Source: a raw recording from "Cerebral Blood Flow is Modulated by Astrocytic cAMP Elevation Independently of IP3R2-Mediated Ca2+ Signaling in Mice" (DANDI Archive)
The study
The authors ask whether raising cAMP in mouse cortical astrocytes changes blood vessel diameter, and whether this needs calcium release through the IP3 receptor type 2. bPAC, a bacterial enzyme that makes cAMP under blue light, is expressed in astrocytes by AAV. Comparisons include control and IP3R2-knockout mice, startle and whisker stimulation.

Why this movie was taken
It is one of many recordings following astrocyte calcium around blue-light pulses of different lengths; it was not chosen for what it shows. A 10-week-old female C57BL/6j bPAC mouse under ketamine-xylazine; somatosensory cortex from above, one-photon macroscope. Left: red astrocytic calcium indicator (brighter when calcium rises); vessels are dark and single cells are not resolved. Right: smoothed brightness change from the first 14 s (mid-grey none, white brighter, black dimmer; ±78.3%). Blue light 14.2 to 14.4 s; its leak into the camera gives an even flash. 150 frames, 0 to 89.4 s, about 0.6 s apart, each averaging 3 raw frames (raw 255-704 of 1600). Fixed contrast, gamma 0.7. No motion or bleaching correction; blood volume, movement and bleaching also alter brightness. Scale not recorded; orientation may be rotated or mirrored.

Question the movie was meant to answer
Does astrocyte calcium fluorescence change after a brief blue-light pulse in a bPAC mouse, and if so when, where and in which direction?

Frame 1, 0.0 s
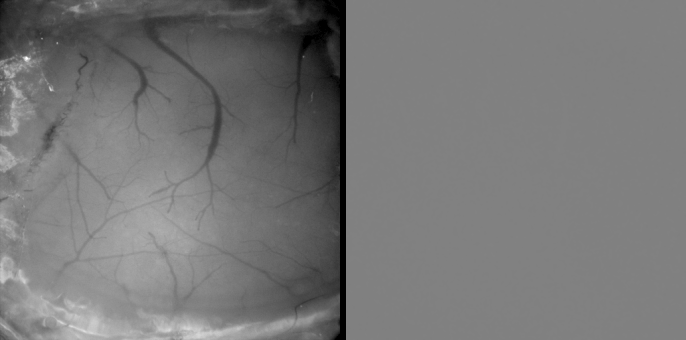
Astrocytes tile the mouse somatosensory cortex here, each filling its own territory with fine processes and wrapping nearby vessels with endfeet. The red indicator reports their pooled calcium: individual cells blur into a continuous glow, brightest in the central and adjacent cortex, where expression, illumination or resting calcium may be higher. Pial vessels stand out because haemoglobin absorbs light and blood lacks the indicator. The thick, dark trunks that taper into short branches are probably veins draining toward the window edge; the thinner, paler, interconnected vessels are probably arteries feeding the tissue.

In astrocytes, Gq-coupled receptors normally raise IP3, which opens IP3R2 on the endoplasmic reticulum and releases calcium. Noradrenaline can drive this pathway during arousal, and ketamine-xylazine is known to suppress such activity. Cyclic AMP is a separate messenger, usually made by the cells' own adenylyl cyclases. Here bPAC lets a 200 ms blue pulse produce it directly, testing whether cAMP alone changes astrocyte calcium.

That pulse is still 14 s away, so the bPAC has not yet been driven. The change map is uniformly neutral, showing no regional calcium departure from the baseline average; one frame cannot reveal absolute calcium or slow drift.

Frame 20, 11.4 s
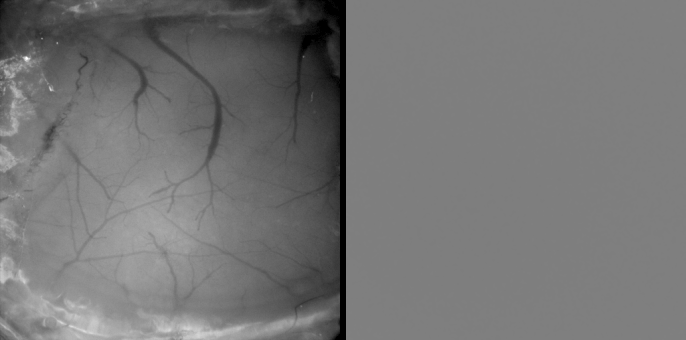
Astrocyte calcium, pooled across the cortex, stays close to its resting level through these 11 s: the indicator glow keeps its pattern, and no patch or wave departs from neutral on the change map. The pial vessels also keep their calibre and branching as far as can be judged here, so there is no visible sign of a large spontaneous dilation or constriction.

This quiet fits ketamine-xylazine anaesthesia, which in other work suppresses the noradrenaline-driven calcium surges that sweep astrocyte networks in awake mice. It does not mean every cell is silent. Brief calcium events in fine processes or endfeet would be averaged away at this resolution, and changes of a few percent would barely register on so wide a scale.

The indicator is already drifting down, by roughly 2% over these 11 s and nearly evenly across the cortex, as bleaching would do, although a slow fall in calcium or gain in blood could look the same. A large change after the pulse would stand out against this, but a loss of a few percent over a minute would not.

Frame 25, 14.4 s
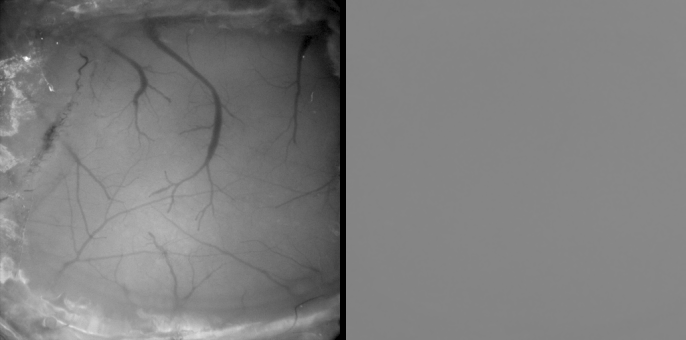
The blue pulse has just reached the astrocytes, and bPAC is presumably starting to make cAMP, but no calcium response can be read yet. Astrocyte calcium held near rest through 13.8 s. At 14.4 s the whole field brightens by only about 3 to 6%, with no patch, wavefront or link to the vessels, as expected from the blue light leaking into the camera. A small calcium rise beneath that flash cannot be excluded.

A lasting signal after so short a pulse would make biological sense. In neurons expressing bPAC, a 50 ms flash produced a cAMP-gated current that peaked within about 1.2 s and then halved in about 10 s (PMC8522238). A 200 ms pulse could therefore raise cAMP within a second or two and hold it up for many more, with calcium following after whatever step links the two.

The pial vessels keep their calibre and branching, so no vascular response is visible either. Only a change that outlasts the flash could be attributed to the tissue.

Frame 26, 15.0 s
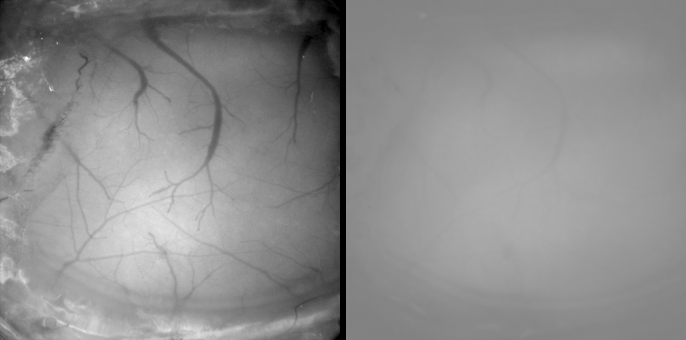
Astrocyte calcium now appears to be rising across most of the exposed cortex, within about a second of the pulse. The indicator is about a quarter above baseline in central cortex, less than a fifth in the surrounding cortex and only 4-5% at the outer margins. This is unlike an even flash: the veins brighten less than the tissue around them, as expected if the added light comes from astrocytes. No wavefront is seen, so the cells probably respond together to shared illumination rather than passing a signal along.

The speed fits how quickly bPAC raises cAMP in neurons. Cyclic AMP could act through PKA, which potentiates IP3-evoked release through IP3R2, but in other cells it sensitises the receptors without opening them alone (PMC5471599), so some resting IP3 would be needed. Epac and phospholipase C could supply more. Some red indicators also brighten directly under blue light: R-GECO1 does, fading with a half-life of 0.6 to 0.9 s (PMC3586699). At this moment such an effect could contribute, so what follows must decide.

The pial vessels keep their calibre, so any vascular response has yet to appear.

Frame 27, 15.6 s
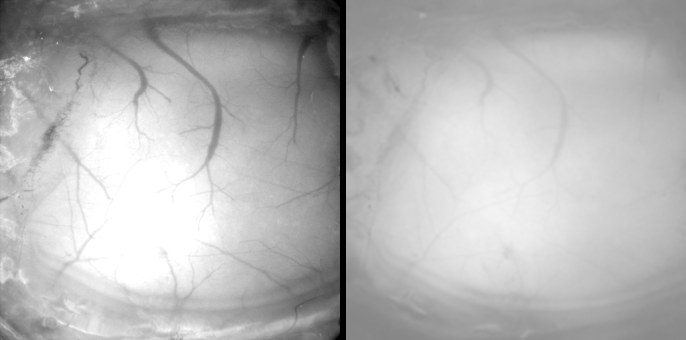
Astrocyte calcium is now surging across the exposed cortex. Indicator brightness has climbed from about a fifth above baseline to roughly two-thirds or more in 0.6 s, more than a second after the light ended. Such a steep late rise makes light leak, or direct blue-light brightening of the indicator, a poor main explanation.

The steepening suggests a regenerative step. Calcium itself helps open IP3 receptors, so cAMP may have pushed stores past a threshold after which release feeds itself. IP3R2 is the likely channel, but this recording alone cannot show that, nor exclude light-evoked arousal.

Nearly all the cortex rises together, less at the margins and over the large veins. Astrocyte-to-astrocyte waves, typically tens of micrometres per second in other work, would be too slow, so the cells probably fire in parallel.

The large veins keep their calibre; finer vessels fade in the centre because the display saturates, not because they constrict.

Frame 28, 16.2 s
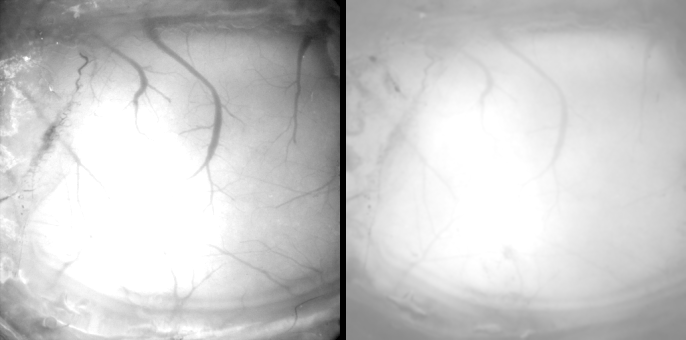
Astrocytes are still releasing calcium faster than they clear it, almost 2 s after the pulse. Across central cortex the indicator has passed the change map's limit, about 78% above baseline, and the surrounding cortex is still climbing. Blood-volume loss or bleaching could hardly brighten tissue this much, so a calcium rise is the best explanation.

The central cortex leads, but the spreading white area is not a calcium wave: tissue around it was already rising and is now crossing the display limit. Because the map shows fractional change, more indicator alone should not make the centre rise further. Stronger blue light or more bPAC there could produce more cAMP, although less background fluorescence would have a similar effect.

Continued release is consistent with bPAC still making cAMP after the light and with calcium promoting its own release, but the peak is hidden by saturation. The large veins keep their calibre; finer central vessels can no longer be judged.

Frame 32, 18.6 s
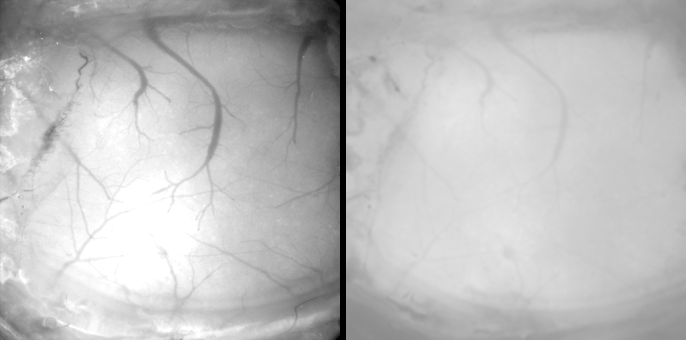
Astrocytes have passed their calcium peak and are now clearing calcium faster than they release it. The surge crested near 16.8 s, about 2.5 s after the pulse, and one step later at the extreme margins. Indicator brightness then fell across the exposed cortex, back within the map's range to about 57% above baseline in central cortex and 45% on the flank farthest from the small veins. Central cortex still stands about a quarter higher than that flank, so the regions keep much of their order as they decline. No retreating front appears, suggesting that cells shut off in parallel, as they switched on.

If cAMP is still raised, as bPAC kinetics in other work suggest, calcium is not simply tracking cAMP. Instead, the burst seems to be self-limiting: high calcium can close IP3 receptors, stores may run down, and SERCA and plasma-membrane pumps remove what was released. This recording cannot separate these.

Fine central vessels reappear as saturation recedes, confirming that their fading was a display effect. The large veins keep their calibre. Blood-volume changes could add a little dimming, but hardly this much.

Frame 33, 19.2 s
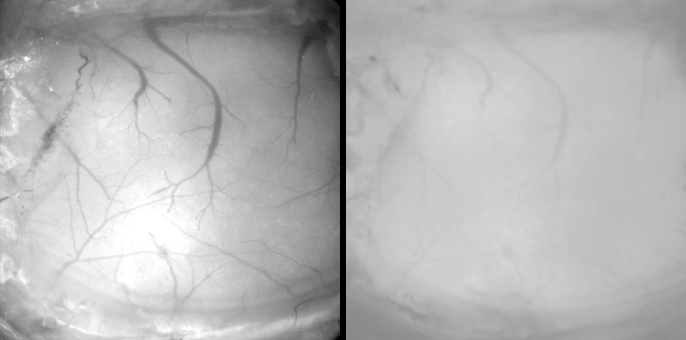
Astrocytes keep clearing calcium, and quickly: in 0.6 s the indicator falls from about 57% to 48% above baseline in central cortex, and from 45% to 39% on the flank farthest from the small veins. Losing about 15% of the remaining rise in one step suggests active removal, probably SERCA refilling the stores and plasma-membrane pumps exporting the rest, with release now much reduced. The indicator's own calcium unbinding may slow the visible fall, so true calcium could be dropping faster.

The proportion lost is nearly the same in both places, so central cortex keeps its relative lead, and no edge retreats, which again favours cells recovering in parallel. Bleaching would not give a loss this fast after the slow drift seen before the pulse.

A pial artery and its branches can now be followed through the central cortex as saturation shrinks, and the large veins keep their calibre. No dilation or constriction is evident, but small arterial changes could be missed, and this artery was hidden during the peak.

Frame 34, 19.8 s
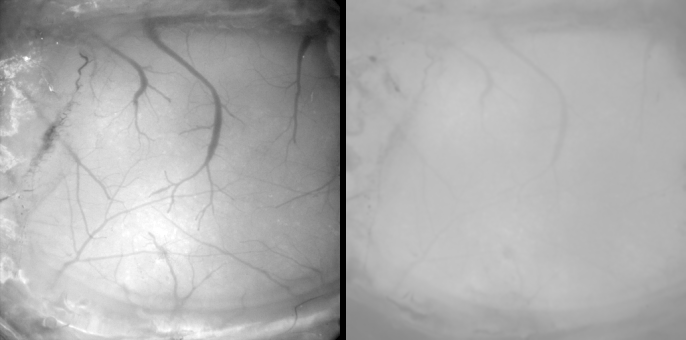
Astrocytes are still clearing calcium, with no sign yet of a second release. The indicator drops from about 48% to 41% above baseline in central cortex, and from 39% to 33% on the far flank, another 15% of the remaining rise. A similar fractional loss in successive steps is what pumps produce when they remove calcium in proportion to how much is left, so SERCA and plasma-membrane pumps probably now outpace a small residual release. Two steps cannot establish an exponential decay, and the indicator's own unbinding could also shape it.

The fall is shared by the whole field, with no retreating edge, and central cortex keeps its proportional lead. If cAMP is still raised 5 s after the pulse, as bPAC kinetics in other work suggest, it is not holding calcium at its peak.

The large veins keep their calibre. The central artery and finer branches are clearer because the tissue around them is dimmer, with no convincing change in width.

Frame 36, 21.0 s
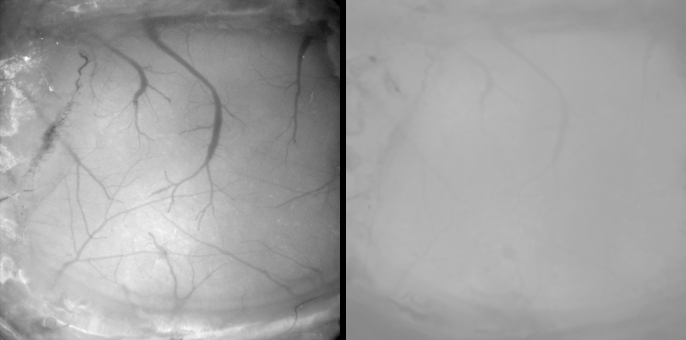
Astrocytes are still clearing calcium, but recovery seems to be slowing. Over 1.2 s the indicator falls from about 41% to 32% above baseline in central cortex, and from 33% to 26% on the far flank. That is 11-12% of the remaining rise per 0.6 s step, where the two earlier steps each removed about 15%. This weakens my suggestion of removal at a constant fraction.

A slower tail could mean that some release or calcium entry persists, perhaps sustained by lingering cAMP, or that mitochondria are returning calcium they took up during the surge. Slow indicator unbinding could also contribute. No second rise appears, and the regions still fall together in proportion, so the far flank stays dimmer mainly because it rose less.

The arteries' faint traces on the change map fade as the surrounding glow declines. Clear dilation should instead add dark edges, so no arterial response is evident almost 7 s after the pulse. The large veins also keep their calibre.

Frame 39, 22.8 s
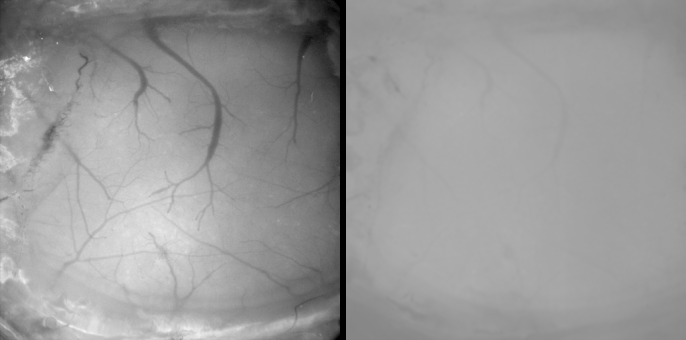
Astrocytes have settled into a slow recovery, with calcium still above its resting level more than 8 s after the pulse. Indicator brightness slips in small, successive steps, from about 32% to 26% above baseline in central cortex and from 26% to about 20% on the far flank, in 1.8 s. That whole interval removes only slightly more of the remaining rise, under a fifth, than single 0.6 s steps did near 19 s, which strengthens the case for a fast clearance phase followed by a slower tail.

Pumps alone could slow as calcium falls toward their working range, but a weak leak or entry kept up by lingering cAMP would look the same. Central cortex and the small-vein flank still hold more signal than the far flank, perhaps because they received more light or express more bPAC.

The veins' faint traces on the change map weaken along with the tissue signal, and no dark borders appear along the arteries. Dilation large enough to resolve is therefore not evident, though diffuse blood-volume gain could contribute to the dimming.

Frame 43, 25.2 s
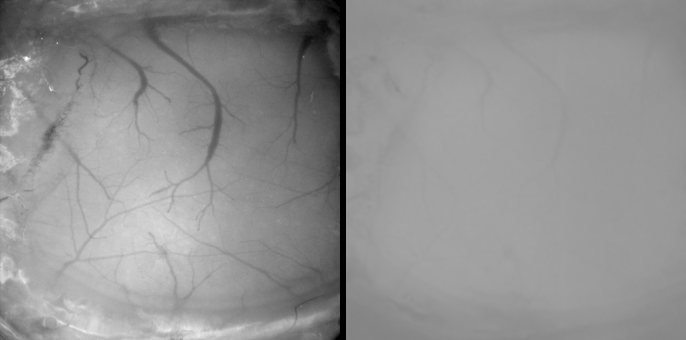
Astrocytes continue their slow return toward resting calcium, with no second release 11 s after the pulse. The indicator eases from about 26% to 21% above baseline in central cortex, and from about 20% to 17% on the far flank, in 2.4 s, a loss of about a fifth of the remaining rise. Per second that is only a little slower than the preceding interval, so over this stretch the tail looks steady rather than stalling on a plateau.

This time course is comparable to the decay of bPAC-driven cAMP in neurons, which halves in about 10 s (PMC8522238). The tail could therefore reflect a weak release or entry that fades with cAMP, but slow pumping of the last excess calcium would look similar. Central cortex keeps its relative lead over the far flank, so the regions are still recovering in proportion.

The pial arteries and veins show no convincing change in calibre, and no dark borders flank the arteries. A small or diffuse dilation remains possible.

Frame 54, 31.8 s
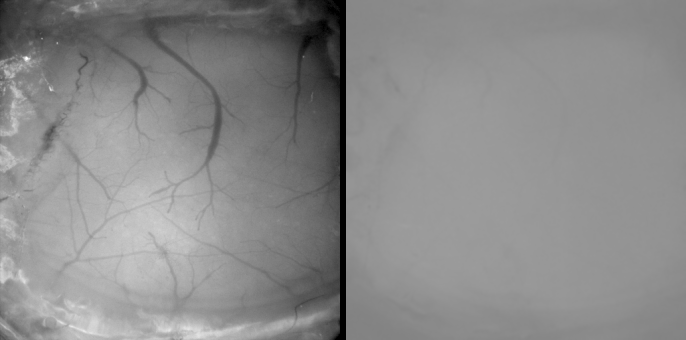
Astrocytes are still edging toward resting calcium, but far more slowly than before, and remain clearly above baseline more than 17 s after the pulse. Over 6.6 s the indicator eases from about 21% to 16% above baseline in central cortex and from 17% to about 12% on the far flank. That is roughly a quarter of the remaining rise, whereas the preceding 2.4 s removed a fifth, so the steady tail has given way to a slower one, with a near-pause around 27 to 30 s.

In other work cAMP falls within tens of seconds of a light flash while PKA activity takes about ten minutes to settle (PMC8522238), so PKA effects that outlast the cyclase could sustain a little release. Pumps working slowly near resting calcium would look the same. A small lasting change in indicator brightness or blood volume could also contribute.

No second surge or wave appears, and the pial vessels keep their calibre. The veins' traces on the change map are almost gone, as expected when the surrounding astrocyte signal fades.

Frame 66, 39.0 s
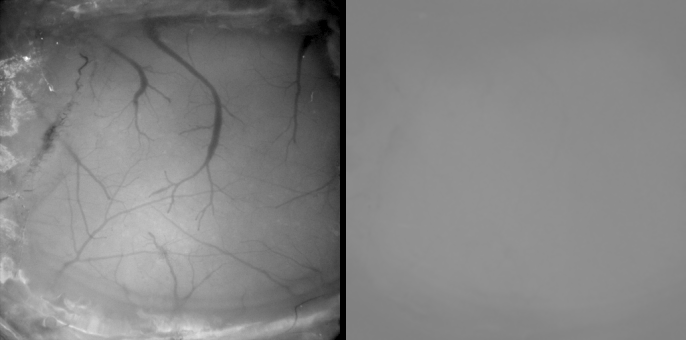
Astrocytes are still clearing excess calcium about 25 s after the pulse, with no second release, but the regions have stopped recovering in step. Over 7.2 s the indicator eases from about 16% to 11% above baseline in central cortex and from 12% to 9% on the far flank. In the cortex around the smaller veins, on one flank, it nearly halves, from about 14% to 7%. No local patch reactivates.

Pumps working near resting calcium could produce such a tail, as could fading cAMP or PKA effects that still permit a little release. A faster fall on one flank could mean quicker clearance there, but equally a local gain in blood, which absorbs light. The slow drift seen before the pulse, if it continues, explains only about one percentage point of the loss in this interval.

The pial arteries and veins keep their calibre, and no dark borders develop beside them. The surge has therefore largely subsided without a resolvable pial response, though dilation of penetrating arterioles or capillaries would be missed here.

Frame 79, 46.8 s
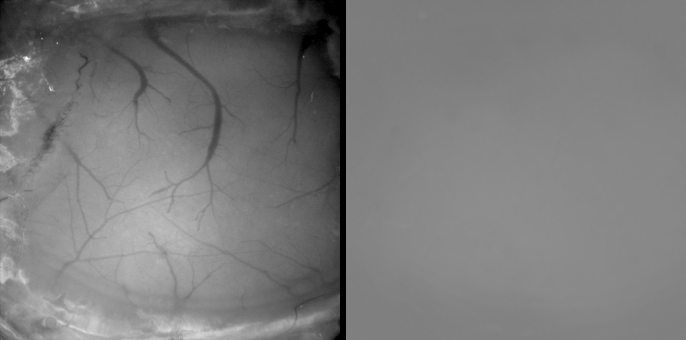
Astrocyte calcium is low and still falling over 32 s after the pulse, without a second surge, and the cortex is now clearly dimming unevenly. Central cortex eases from about 11% to 8% above baseline and the far flank from 9% to 6%, while the cortex around the smaller veins falls from 7% to neutral. That flank loses nearly twice as many percentage points as central cortex.

The flank and centre fell together during the fast phase, so their pumps seem equally able, which makes a purely local difference in calcium clearance less likely, though it remains possible. A local gain in blood, which absorbs light, could add to the fall near the veins. Bleaching should not single out this flank, and the flank's loss, almost 0.9% per second, is about six times the drift seen before the pulse.

The pial vessels keep their calibre and no dark borders appear beside them, so any such blood-volume gain would have to be diffuse or too small to resolve.

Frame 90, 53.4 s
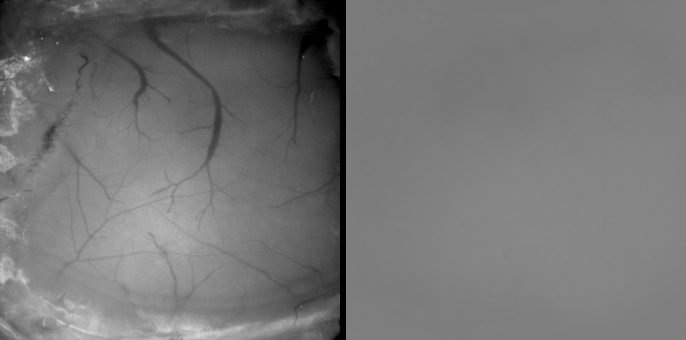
Astrocyte calcium shows no second surge about 39 s after the pulse, and the uneven dimming is spreading. Central cortex eases from about 8% to 3.5% above baseline and the far flank from 6% to just over 3%, while the flank around the smaller veins slips from neutral to about 5% below it. The dim territory has widened from that flank toward central cortex.

Below-baseline brightness is not by itself a calcium undershoot. The indicator was already drifting down before the pulse, and the same drift would by now put rest several percent below its starting brightness, so central astrocytes may still hold a small excess. Drift alone does not explain the rate, since the flank loses about 0.75% per second, some five times faster. Calcium clearance ending at different times, or blood volume rising first on the flank, would fit; blood-related dimming can vary between cortical regions in other work (PMC12119086).

The pial vessels keep their calibre, and the dimming is diffuse rather than bordering them, so any blood gain would probably lie in unresolved microvessels.

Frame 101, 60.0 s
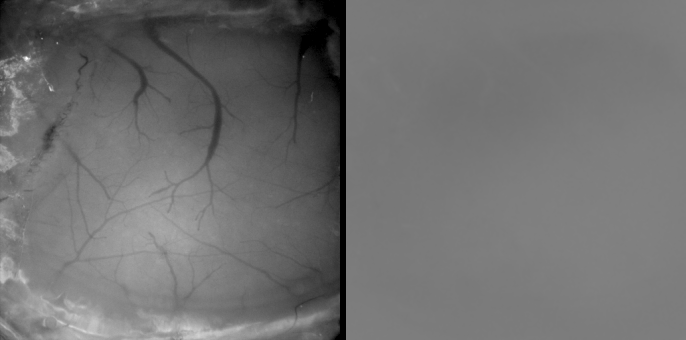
Astrocyte calcium shows no new release about 46 s after the pulse, while the dimming advances across the cortex. Central cortex falls from about 3.5% above baseline to just below neutral, and the far flank from just over 3% to about neutral. The flank around the smaller veins, now about 7.5% below baseline, is slowing. The fall is therefore sequential, spreading gradually from that flank into central cortex, without a sharp front.

A field-wide bleach cannot move across tissue in this way, and central cortex is losing signal about five times faster than it drifted before the pulse, so bleaching is at most a background contribution. A diffuse rise in microvascular blood that reaches regions in turn, or astrocytes returning to or below resting calcium in turn, fits better. The second could arise if release falls below its resting rate as the pumps keep working, but the signal cannot tell them apart.

One of the small veins reappears faintly paler than its surroundings on the change map, so the tissue is dimming more than the vein. The pial vessels keep their calibre, which argues against visible venous widening as the cause.

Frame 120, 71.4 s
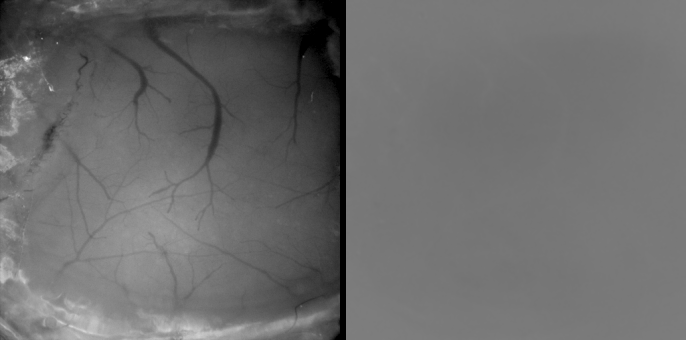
Astrocytes show no new calcium release 57 s after the pulse, and the fall below starting brightness has now crossed nearly the whole exposed cortex. The flank around the smaller veins has levelled off near 8% below baseline, while central cortex falls from just under neutral to about 6% below, and the far flank from neutral to more than 4% below. The indicator dropped past 3% below baseline at about 50 s near the small veins, about 62 to 65 s in central cortex and 68 s on the far flank.

That order means one slow change reached the regions in turn over nearly 20 s, rather than a loss confined to the flank. It is much slower than the surge, which rose across the same cortex within a few tenths of a second. A blood-volume gain recruited region by region, or calcium settling to or below rest in sequence, could do this; the levelling of the flank also argues against simple bleaching, which should have continued there.

Some veins look faintly paler than their surroundings on the change map, meaning that the tissue dims more than they do. Pial arteries and veins keep their calibre.

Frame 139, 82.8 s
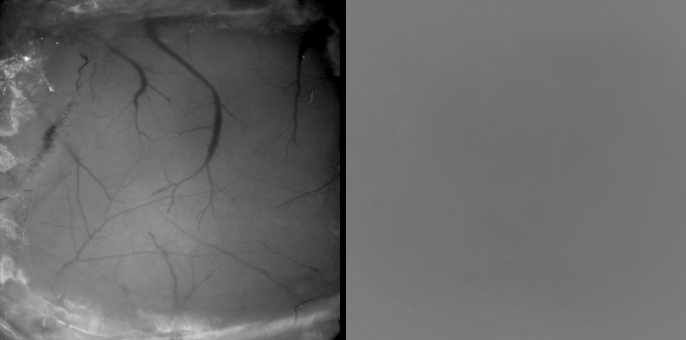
Astrocytes release no further calcium through 68 s after the pulse, and the late dimming is completing its spread. Central cortex eases from about 6% to nearly 10% below baseline and the far flank from more than 4% to about 8% below, while the flank around the smaller veins stays level near 8%. The regions are now almost equally dim, with central cortex slightly the darkest and the outer margins least affected at about 4%.

No turn back toward baseline is visible, even on the flank that dimmed first and has been level for some 20 s. If calcium fell below rest because stores were depleted, refilling should eventually restore it, so a loss this lasting makes a sustained, diffuse blood gain or accumulated bleaching more likely as contributors, though a prolonged calcium undershoot remains possible. The smallest loss at the margins, where there is probably less indicator or weaker excitation light, would suit bleaching or calcium equally.

The main vein stays faintly paler than the tissue on the change map, and pial arteries and veins keep their calibre. Visible vessel widening therefore does not explain the dimming.

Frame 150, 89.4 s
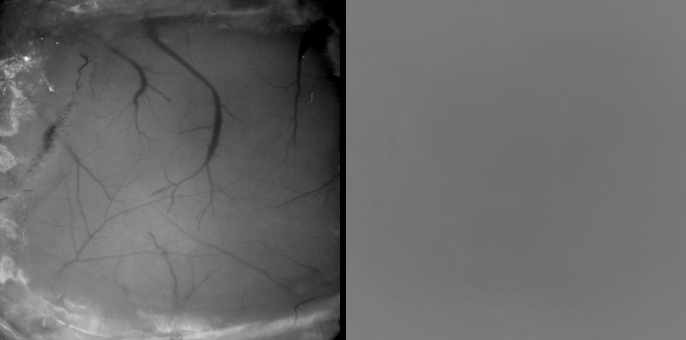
Astrocytes end the recording quiet: no second calcium release has followed the surge in the 75 s since the pulse. The indicator holds about 10% below its starting brightness in central cortex and about 8% below on both flanks, with little change over these 6.6 s and no sign of recovery. Bleaching, a diffuse gain in absorbing blood and a long calcium undershoot all remain possible contributors, although bleaching alone would not have swept across the cortex and then levelled.

The main vein stays slightly paler than its surroundings on the change map. The brain shows no measurable movement, so this steady trace probably means that signal was lost mainly from the labelled tissue, not from the blood-filled vein. The pial arteries and veins keep their calibre.

Overall, astrocytes across the exposed cortex answered one brief pulse with a single, nearly synchronous calcium rise, cresting about 2.5 s later and losing over two-thirds of its height within 10 s of the pulse. This fits cAMP triggering a self-limiting release from stores, but showing that bPAC and IP3R2 are required needs the control and knockout mice.

